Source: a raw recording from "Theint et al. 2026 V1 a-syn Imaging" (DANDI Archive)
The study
Thy1-jRGECO1a mice were injected in primary visual cortex (V1) with alpha-synuclein pre-formed fibrils, which seed aggregates, or a control solution, then imaged awake through a cranial window over the following months. The collection was made to study how cortical alpha-synuclein pathology affects spontaneous and visually evoked activity.

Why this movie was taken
It is one of many sessions, not chosen for what it shows, and may be uneventful. Mouse 122 (male), awake and head-fixed, 7 months after injection; fibrils or control is not stated. Two-photon imaging of V1, 200 µm deep. jRGECO1a brightens when neurons and their processes fire; aggregates are not reported. Left: fluorescence, fixed contrast. Right: dF/F against each pixel's 30th percentile, 0% (black) to +60% (white), smoothed, with dim pixels damped; faint flickering grain is photon noise. By protocol, gratings in one of 8 directions were shown for 1 s with 3 s of gray between; onsets and directions are not in the file. Excerpt of 59.6 s, 150 frames, four raw frames (10 Hz) averaged each, about 0.4 s apart; pixels 1.1 µm. Rigidly aligned; depth motion and bleaching uncorrected.

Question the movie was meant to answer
What activity, if any, occurs in this field during grating presentation, where and when?

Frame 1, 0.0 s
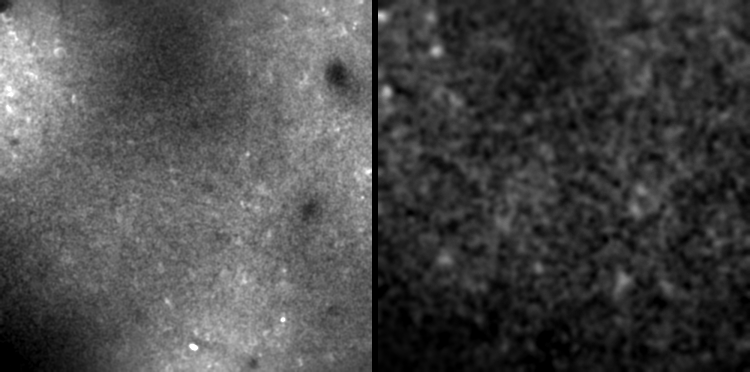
Layer 2/3 of visual cortex is already active here: the felt of dendrites and axons stands about 11% above its usual quiet level across the field, so many processes have probably just received shared input. In Thy1 lines the sensor is carried mainly by excitatory pyramidal neurons, and more strongly in layer 5 than in layer 2/3 (PMC6181368), so part of the felt may be apical dendrites of deeper cells. Spikes open voltage-gated calcium channels and calcium brightens jRGECO1a; in visual cortex of these mice its half-decay is only 110-180 ms (PMC6181368), so each 0.4 s frame sums a brief burst.

Few cell bodies are outlined. Round dark gaps are probably blood vessels cut across, and the broader dim areas probably lie beneath surface vessels. Compact, very bright puncta may be sensor accumulated in lysosomes, as this sensor does, or lipofuscin; they cannot be read as alpha-synuclein aggregates.

A cell-sized wedge, and above it a pair of small spots forming a faint ring, are raised further, perhaps pyramidal somata. One frame cannot separate them from noise.

Gratings should drive orientation-tuned neurons through thalamic and recurrent input. The test is whether cells or neuropil rise together at roughly 4 s intervals, or fire independently, as locomotion and arousal can also provoke.

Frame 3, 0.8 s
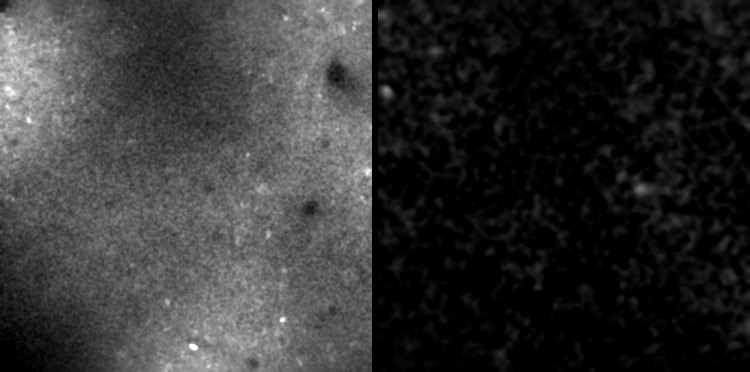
The neuropil across the field loses its shared calcium signal, from about 11% above quiet at 0.0 s to 4% at 0.4 s and 1% at 0.8 s. Calcium is being pumped out and jRGECO1a is releasing it as a common bout of input ends, perhaps a grating response or arousal that began before the excerpt.

One of the two spots above the wedge behaves differently: it stays bright at 0.4 and 0.8 s while the neuropil empties around it. Its cell-sized outline and its lag behind the felt suggest a pyramidal soma that keeps firing briefly after the shared input has passed its peak. The wedge has faded by 0.4 s, so its activity, if real, was brief.

A body at the opposite edge also persists through 0.8 s, perhaps another active cell. Tissue movement in depth could imitate such local changes, but the bright puncta and vessel profiles elsewhere hold their places. A repeat near 4 s intervals would favour visual drive.

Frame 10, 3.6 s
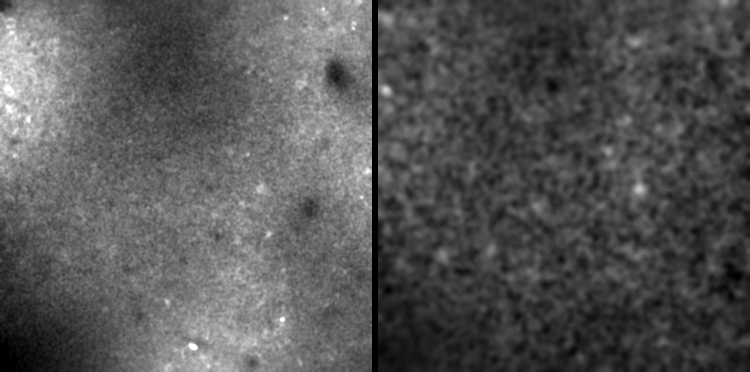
The neuropil stays quiet until about 2.0 s, then regains calcium in two phases: a faint rise from 2.4 s, strongest in the lower right around 2.8 s, then a jump across nearly the whole field to about 16% above quiet at 3.6 s. So broad a signal probably sums weak calcium entry in many dendrites and axons receiving shared input. The return 3.6 s after the opening elevation roughly fits the grating cycle, but one repeat cannot exclude arousal or locomotion, and the lead-in argues against a single sharp onset.

With the jump, a compact cell-sized body lights up where one of the opening spots stood, left of the central-right vessel. The same cell responding twice with the field is what a visually driven pyramidal neuron would do.

Other structures follow their own timing. The left-edge body is brightest at 1.6-2.0 s, when the neuropil is lowest, a spot on the left stays raised from 2.4 to 3.2 s, and a body at the lower edge glows at 2.8 and 3.2 s beside an unchanged punctum and vessel. These are probably cells or dendrites firing independently between the shared responses, though small shifts in focus remain possible.

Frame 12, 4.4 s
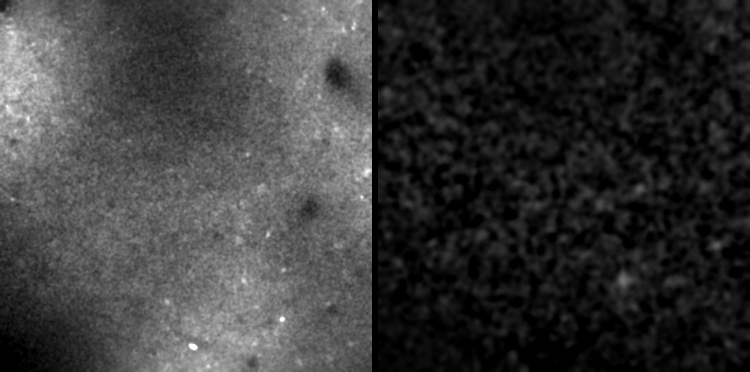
The neuropil loses its shared signal quickly: it is still about 12% above quiet at 4.0 s, though dimmer toward the lower part, and 4% at 4.4 s. A plateau of about half a second to a second could match a 1 s grating. A fall this steep is within reach of the sensor, whose half-decay in visual cortex of these mice is 110-180 ms (PMC6181368), so it can follow directly from synaptic drive ending and calcium being cleared.

The compact body left of the central-right vessel is sharpest at 4.0 s, triangular like a pyramidal soma, and fades to a trace by 4.4 s. It lies where one of the opening spots stayed bright, so this cell has now joined two shared rises.

A separate patch lower in the field rises at 4.4 s, against the general fall. It occupies the site of the opening wedge, so a second cell is probably firing again, slightly later than its neighbour. Nearby bright puncta stay in place, which makes a change of focus the less likely explanation for either cell.

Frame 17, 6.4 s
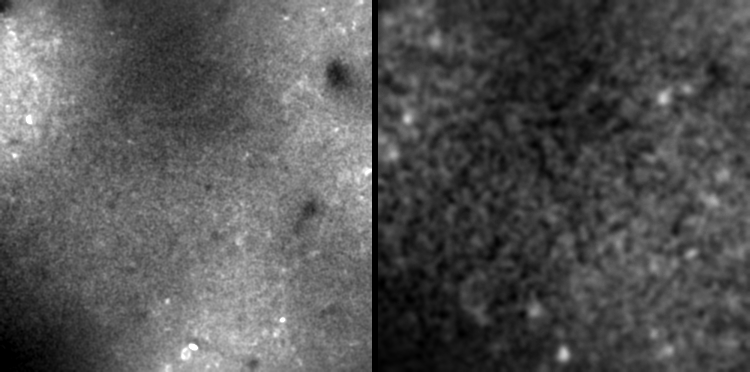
The neuropil stays quiet from 4.8 to 5.6 s, then regains a field-wide signal by 6.0 s that reaches about 16% above quiet at 6.4 s, strongest in the lower right. Shared calcium entry into many dendrites and axons could produce this, but it peaks only 2.8 s after the last peak, too soon for the next grating. Arousal or locomotion can add such input to visual cortex.

Movement in depth is a real rival for this particular rise, because the fine pattern of puncta and dark profiles departs from its usual arrangement at 6.4 s more than at most other moments.

Beside the brightest lower punctum, a faint outline that was already present fills into a bright ring at 6.4 s, with a dark centre. It is probably a pyramidal soma firing around a nucleus that excludes the sensor: the punctum and vessel touching it do not change, as they should if the focus had moved there. A left-side punctum brightens more gradually and could be either active or refocusing. The lower patch seen at 4.4 s is gone by 4.8 s, too brief to call sustained activity.

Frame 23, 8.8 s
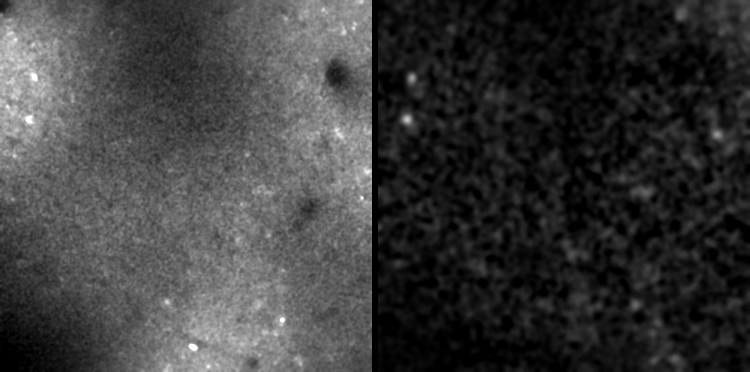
The neuropil never fully clears the 6.4 s signal: it holds about 11% above quiet through 7.2 s, then takes up calcium across the field within one frame, reaching about 21% at 7.6 s, the strongest response so far and largest on the right. It then fades to 15, 9 and 5% by 8.8 s. This tail is slower than the sensor's own decay, so the shared input probably tapers over about a second rather than stopping at once. The peak comes exactly 4.0 s after the one at 3.6 s, which supports a grating rhythm; the 6.4 s rise remains off it.

Several cells join. The compact body left of the central-right vessel lights again, a small central one is bright from 7.6 to 8.4 s, and another below that vessel peaks at 8.0 s. They are probably visually driven somata or thick dendrites, each with its own strength and delay. A curved line at lower right, probably a dendrite or axon, stands out only at 7.6 s.

The ring-shaped soma beside the brightest lower punctum has dimmed to a faint outline by 6.8 s, a brief burst. Left-side puncta bright at 8.4-8.8 s outlast the neuropil, either as active cells or through a local shift in focus.

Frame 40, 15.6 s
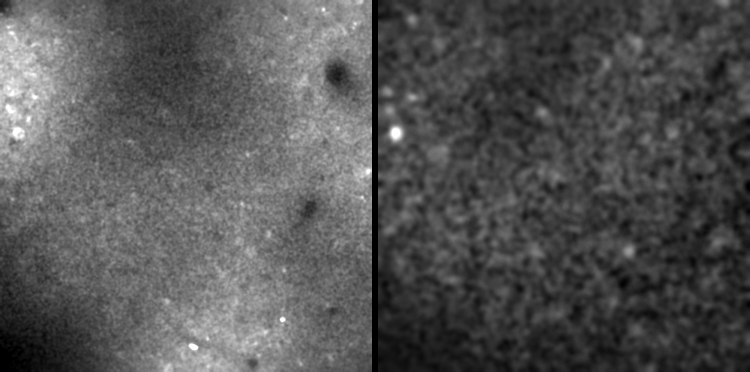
The neuropil clears calcium to its lowest level so far at 9.2-9.6 s, about 6% below its usual quiet level, then rises field-wide to a peak at 11.6 s, is quiet from 12.8 to 14.8 s, and rises evenly again at 15.6 s. With 3.6 and 7.6 s, four peaks now fall exactly 4.0 s apart, which strengthens the case for shared grating-driven input, although onsets are unknown.

Cells fire both with and between these peaks. The body left of the central-right vessel responds at 12.0-12.4 s, just after the neuropil, and a small ring with a dark centre lights below it at 12.0 s, close to the wedge seen earlier. These are probably pyramidal somata, since jRGECO1a is kept out of the nucleus.

The ring-shaped soma beside the brightest lower punctum fires again at 10.8-11.2 s, starting before the shared peak, and a small structure near the right edge flashes at 10.0 s while the neuropil is low. At 15.6 s a cell-sized body fills in at the left edge. Its neighbours keep their shape in each case, so these are probably individual cells firing rather than the tissue refocusing.

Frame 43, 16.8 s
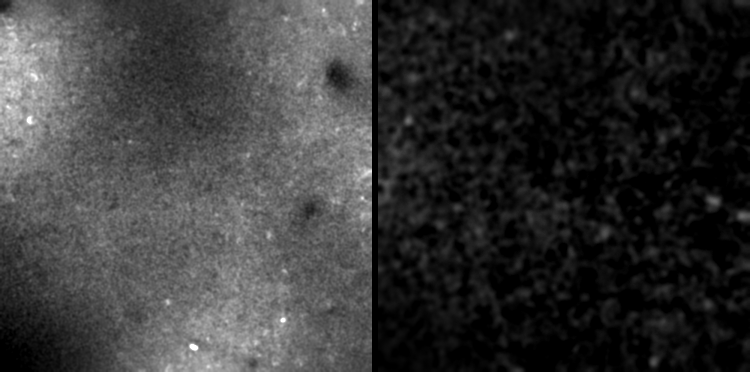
The neuropil clears its shared calcium signal in steps, from 15% above quiet at 15.6 s to 10, 6 and 3% by 16.8 s, when the left side keeps slightly more than the right. A tail of over a second is several times the sensor's own half-decay, so the shared input itself probably tapers off, as a grating response could.

The cell-sized body that filled in at the left edge at 15.6 s weakens at 16.0 s and is gone by 16.4 s. The small bright punctum and the dark profile next to it keep their places throughout, so this was probably one neuron firing with the shared response for under a second, not a structure passing through focus. No soma stays lit.

Two small spots near the right edge emerge only at 16.8 s, against the general decline. They could be locally active processes, and one frame cannot decide.

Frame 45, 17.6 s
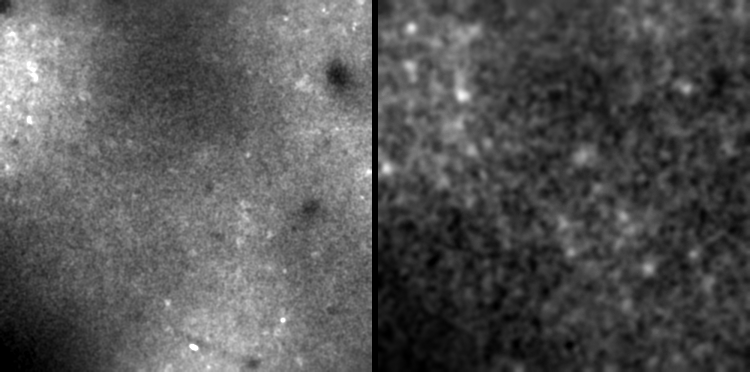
The neuropil regains calcium in two steps, to about 10% above quiet at 17.2 s and 16% at 17.6 s, greatest in the upper left and weak in the lower left, where dim pixels are damped. It comes only 2.0 s after the 15.6 s peak, so like the 6.4 s event it does not fit one response per 4 s grating cycle. Arousal or locomotion could deliver such input. It also carries many small bright spots at once, more than the on-rhythm rises do, as if a different and more scattered set of processes were engaged.

A compact spot with a faint streak above it emerges in the upper left at 17.2 s and strengthens at 17.6 s, perhaps a dendrite or small soma taking up calcium. A patch near the centre appears at 17.2 s and persists, which makes noise less likely for both.

The fine pattern of landmarks departs most from its usual arrangement at 17.6 s. That could come from so many structures lighting together, or from tissue movement, so movement stays a serious alternative for this rise. The right-edge spots from 16.8 s have faded, giving no evidence of sustained firing.

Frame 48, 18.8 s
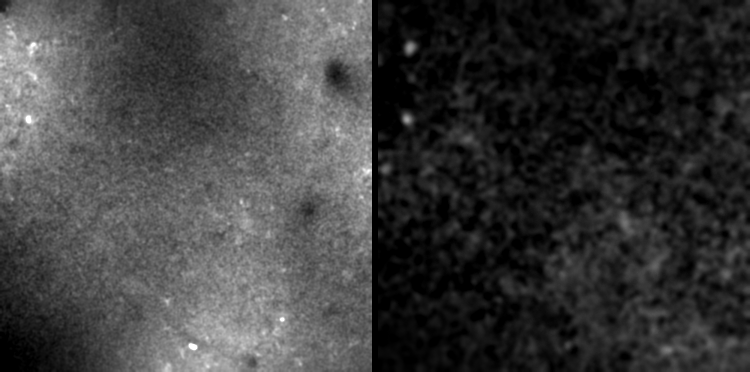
The neuropil clears the 17.6 s calcium signal over about a second: the central patch and most of the right-side spots fade by 18.0 s, the upper left holds through 18.4 s, and by 18.8 s the signal is much reduced, with a faint haze at lower right. This gradual fall suggests input tapering off rather than stopping. The haze could be residual activity or the start of another rise.

In the upper left, the compact spot gives way at 18.0 s to a thin, bent line with a diffuse patch below it, and only the patch remains faintly afterward. This is probably a dendrite or axon taking up calcium, so a small soma now looks less likely.

Two isolated left-side spots stand out at 18.8 s while the neuropil is low. The upper one is a cell-sized body that was not visible at 17.6 s and appears among landmarks that hold still, so it is probably a neuron firing on its own. The lower one is a punctum whose brightness has varied slowly, and it could be active or drifting in focus.

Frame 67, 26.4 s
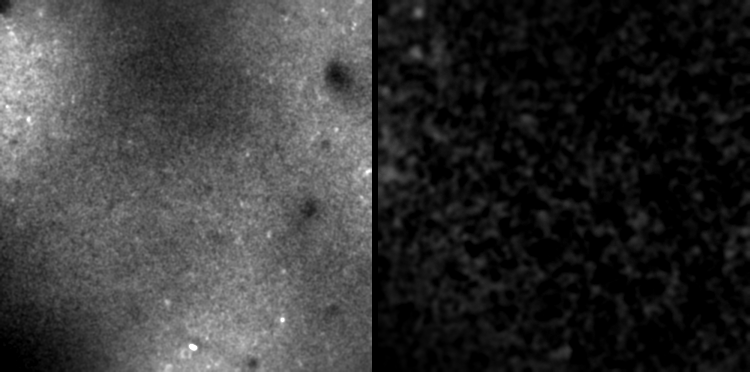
The neuropil takes up calcium across the field twice more, peaking at 19.6 s (strongest in the upper left) and 23.6 s (more even). Peaks at 3.6, 7.6, 11.6, 15.6, 19.6 and 23.6 s are 4.0 s apart, far more regular than arousal alone would be, so shared grating-driven input is now the leading explanation.

Between them, the whole field falls about 12% below its usual quiet level at 21.2 s and recovers by 22.0 s. The compact puncta dim much less than the felt around them and the fine pattern stays intact, so a drop in excitation, light absorption by vessels or a change of focus fits poorly. Ongoing activity in the network may pause briefly after the response.

The body left of the central-right vessel is bright from 23.6 to 24.4 s and dark again by 25.2 s, with a faint glow below it at 24.0 s: probably the same pyramidal cell that answered earlier rises. Another, below that vessel, responds at 20.0 s instead, as cells tuned to different directions would. At 25.2-25.6 s a soma on the far side of the brightest lower punctum fires during quiet neuropil. No cell is still lit at 26.4 s.

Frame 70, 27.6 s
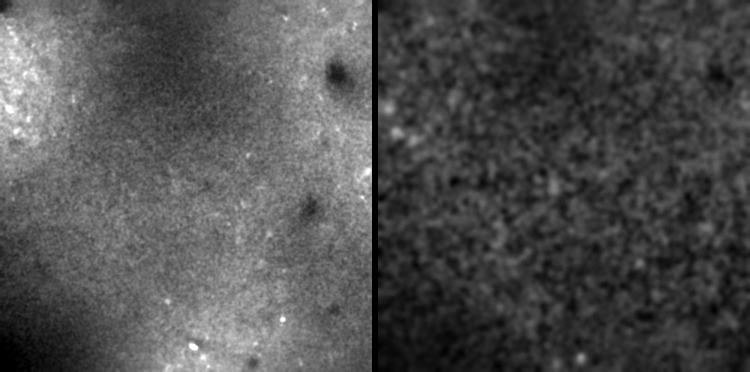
The neuropil takes up calcium across most of the field again: it is quiet through 26.8 s, rises to 8% above quiet at 27.2 s and more evenly to 13% at 27.6 s. Many dendrites and axons are probably receiving shared input. The rise follows those at 3.6, 7.6, 11.6, 15.6, 19.6 and 23.6 s, so seven peaks now keep a 4.0 s interval without drifting. That makes grating drive the leading explanation for these rises, although the off-cycle ones still need another cause.

Individual cells light around it. An intense left-edge spot appears for one frame at 27.2 s, before the shared peak, while a body beside the brightest lower punctum and another at the left edge, at the site that filled in at 15.6 s, rise with the peak at 27.6 s. Puncta next to them hold still, so they are probably separate neurons firing, some early and some with the grating response, although a small shift of focus at the left edge cannot be excluded.

A short oblique streak near the right edge is clearest at 27.2 s and has merged into the haze by 27.6 s. It may be a dendrite activated early, but one frame is weak evidence.

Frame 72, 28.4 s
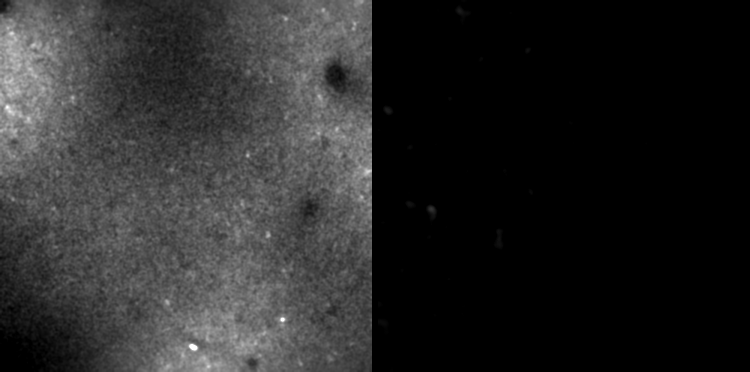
The neuropil loses its shared calcium signal in two steps. It falls from 13% to 4% above quiet by 28.0 s, most completely at lower right, then drops to 10% below its quiet level almost everywhere by 28.4 s. The first step is calcium clearing after a brief common input; the sensor's half-decay of 110-180 ms (PMC6181368) allows a fall this fast. The second takes the felt below its usual resting fluorescence, as at 21.2 s. Puncta dim far less than the felt and the fine pattern is preserved, so neither an excitation dip nor defocus explains it well. Probably the ongoing input that normally keeps some calcium in these processes pauses after the response, perhaps through inhibition, though nothing here reports inhibition directly.

A compact body near the centre is brightest at 28.0 s, after the neuropil has begun to fall. It rose with earlier on-rhythm responses too, so it is probably a small soma or thick dendrite driven by the same input and clearing slightly later. By 28.4 s it is dark, and only a faint streak remains left of centre. No soma shows sustained firing.

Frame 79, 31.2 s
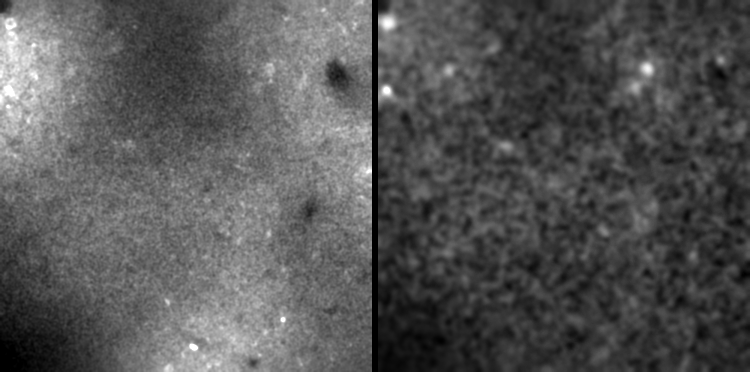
The neuropil sinks to its lowest level yet, about 15% below quiet at 28.8 s, and recovers gradually, reaching quiet only at 30.8 s. A pause of roughly two seconds in ongoing network activity would explain this; the fine pattern of landmarks stays intact, so the felt is dimmer rather than out of focus. A spot on the left flashes at 30.0 s during the recovery, at the same place as at 2.4-3.2 s, probably a cell or dendrite active on its own.

Calcium then jumps across the field to about 16% above quiet at 31.2 s. The peak comes 3.6 s after the last, 0.4 s earlier than the 4.0 s rhythm kept until now, so arousal or spontaneous activity may have added to or advanced the expected response.

Ring-like bodies light at the left edge and in the upper right at 31.2 s, matching the strongest local signals. They are probably pyramidal somata firing around sensor-poor nuclei: the left-edge ring has a faint outline beforehand and brightens by about 20% in one frame. The fine pattern changes more than usual in this frame, so some refocusing is possible, and stimulus-locked movement could share the rhythm.

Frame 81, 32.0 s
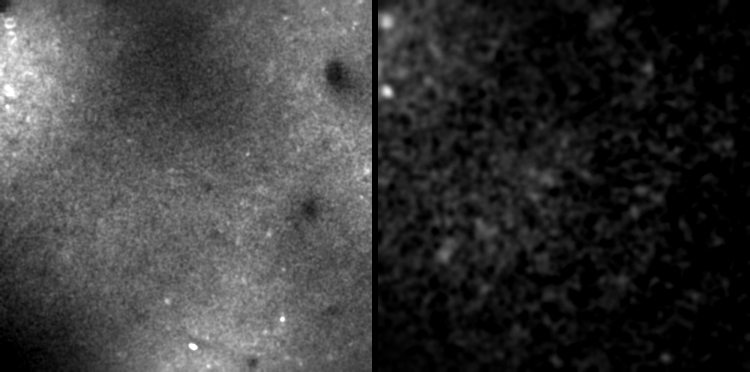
The neuropil clears the 31.2 s calcium signal to about 8% above quiet at 31.6 s and 4% at 32.0 s, near its floor on the right while the left and centre keep a weak haze. This suits calcium extrusion as a brief shared input ends. The lopsided residue probably reflects uneven activity.

Single cells now part company with the felt. The upper-right body weakens at 31.6 s and is only a trace at 32.0 s, a brief burst. The ring-shaped body at the left edge stays about 20% above its resting level through 32.0 s while the neuropil around it empties, and a second left-edge body below it does the same. Their neighbours keep their places, so these are probably neurons that go on firing after the shared input has passed.

A patch at lower left brightens at 31.6-32.0 s, at a site that also lit with the 0.0, 3.6 and 7.6 s responses. It is slightly later than the field-wide jump and exactly on the 4.0 s rhythm, so it may be a visually driven cell whose timing follows the grating more closely than the neuropil did this time.

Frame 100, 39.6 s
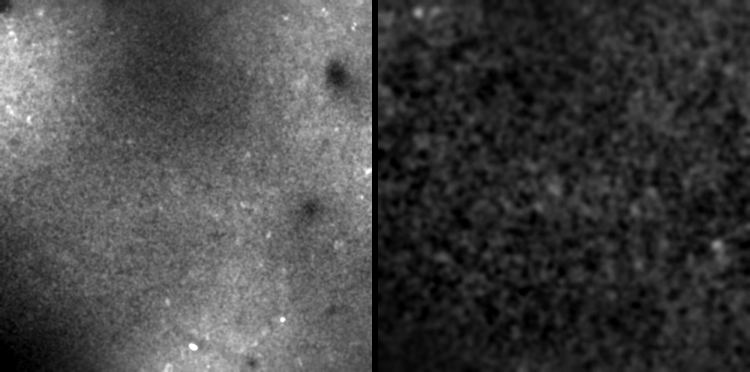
The neuropil completes two more calcium cycles. After a weak, off-rhythm bump at 33.2 s it sits slightly below its quiet level from 33.6 to 34.8 s, except toward the lower right, then rises field-wide at 35.6 s, fades by 36.4 s, and rises evenly again at 39.6 s. Both peaks return to the 4.0 s rhythm, so the early 31.2 s jump did not reset it. A clock that survives such an interruption is what an external stimulus would impose, and it fits shared grating-driven input.

The ring-shaped soma at the left edge, lit since 31.2 s, stays above rest until about 35.2 s. Some four seconds of raised calcium, outlasting the neuropil and not following the gratings, is sustained firing by one cell. The body below it is bright again from 36.8 to 38.8 s as the neuropil empties, with its own timing.

Other cells do follow the shared rhythm. The body left of the central-right vessel responds at 32.4 s, the small central one at 36.0 s, and a compact body below that vessel at 39.6 s, where it also lit at 8.0 and 20.0 s. Different cells answering different cycles is what direction-tuned neurons would do.

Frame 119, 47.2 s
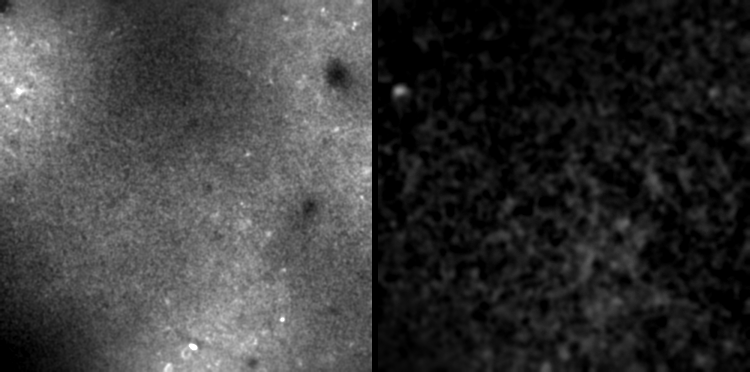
The neuropil runs through almost two more calcium cycles. It falls to its floor by 40.4 s, rises partially at 42.0 s (8% above quiet, strongest in the upper left), then strongly and evenly to about 17% at 43.6-44.0 s, collapses to 14% below quiet at 46.0 s, and at 47.2 s is rising again, first low in the field. The 43.6 s peak is exactly on the 4.0 s rhythm. The smaller 42.0 s rise is off it, so arousal-related input may add to visual drive. The deep trough, like that at 28.8 s, leaves the puncta and fine pattern largely intact, so it is probably a pause in ongoing activity.

With the 43.6-44.0 s peak, several cell-sized bodies light: a small one left of centre at 43.6 s, then the recurring cell left of the central-right vessel and a left-edge body at 44.0 s. They are probably visually driven neurons, each briefly active. Between peaks, the ring-shaped soma beside the brightest lower punctum fires again around 41.2 s, and left-edge bodies flash at 46.0 and 47.2 s at different sites, probably separate cells firing spontaneously. The body that lit at 39.6 s is dark by 40.8 s. A faint curved streak at 47.2 s may be an active dendrite.

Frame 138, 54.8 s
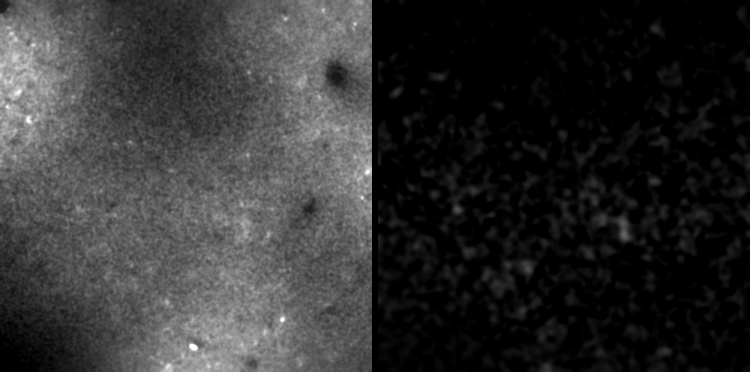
The neuropil completes its rise at 47.6 s, when calcium jumps across the field to 12% above quiet, exactly on the 4.0 s rhythm, and then collapses to 14% below quiet by 48.8 s. It recovers by 49.6 s and rises evenly to a weaker peak at 51.6 s, again on time, clearing by 52.4 s with a residue on the left. A further rise from 52.8 s, mainly central and right, reaches 7% at 54.0 s and is gone by 54.4 s. It falls midway between expected responses, so arousal or movement may add to visual drive.

The deep trough again leaves the fine pattern largely intact outside the left edge, so a brief pause in ongoing activity is likelier than refocusing.

Cells join the shared peaks: a body beside the brightest lower punctum at 47.6-48.0 s, as at 27.6 and 35.6 s, and several compact bodies at 52.0 s. Others fire off them: one body low in the field flashes for a single frame at 52.8 s, and a left-side spot at 54.4 s, at the same site as at 30.0 s. A short streak left of the central-right vessel at 54.8 s lies where a structure glowed at 10.4 and 19.2 s, perhaps a dendrite with its own timing.

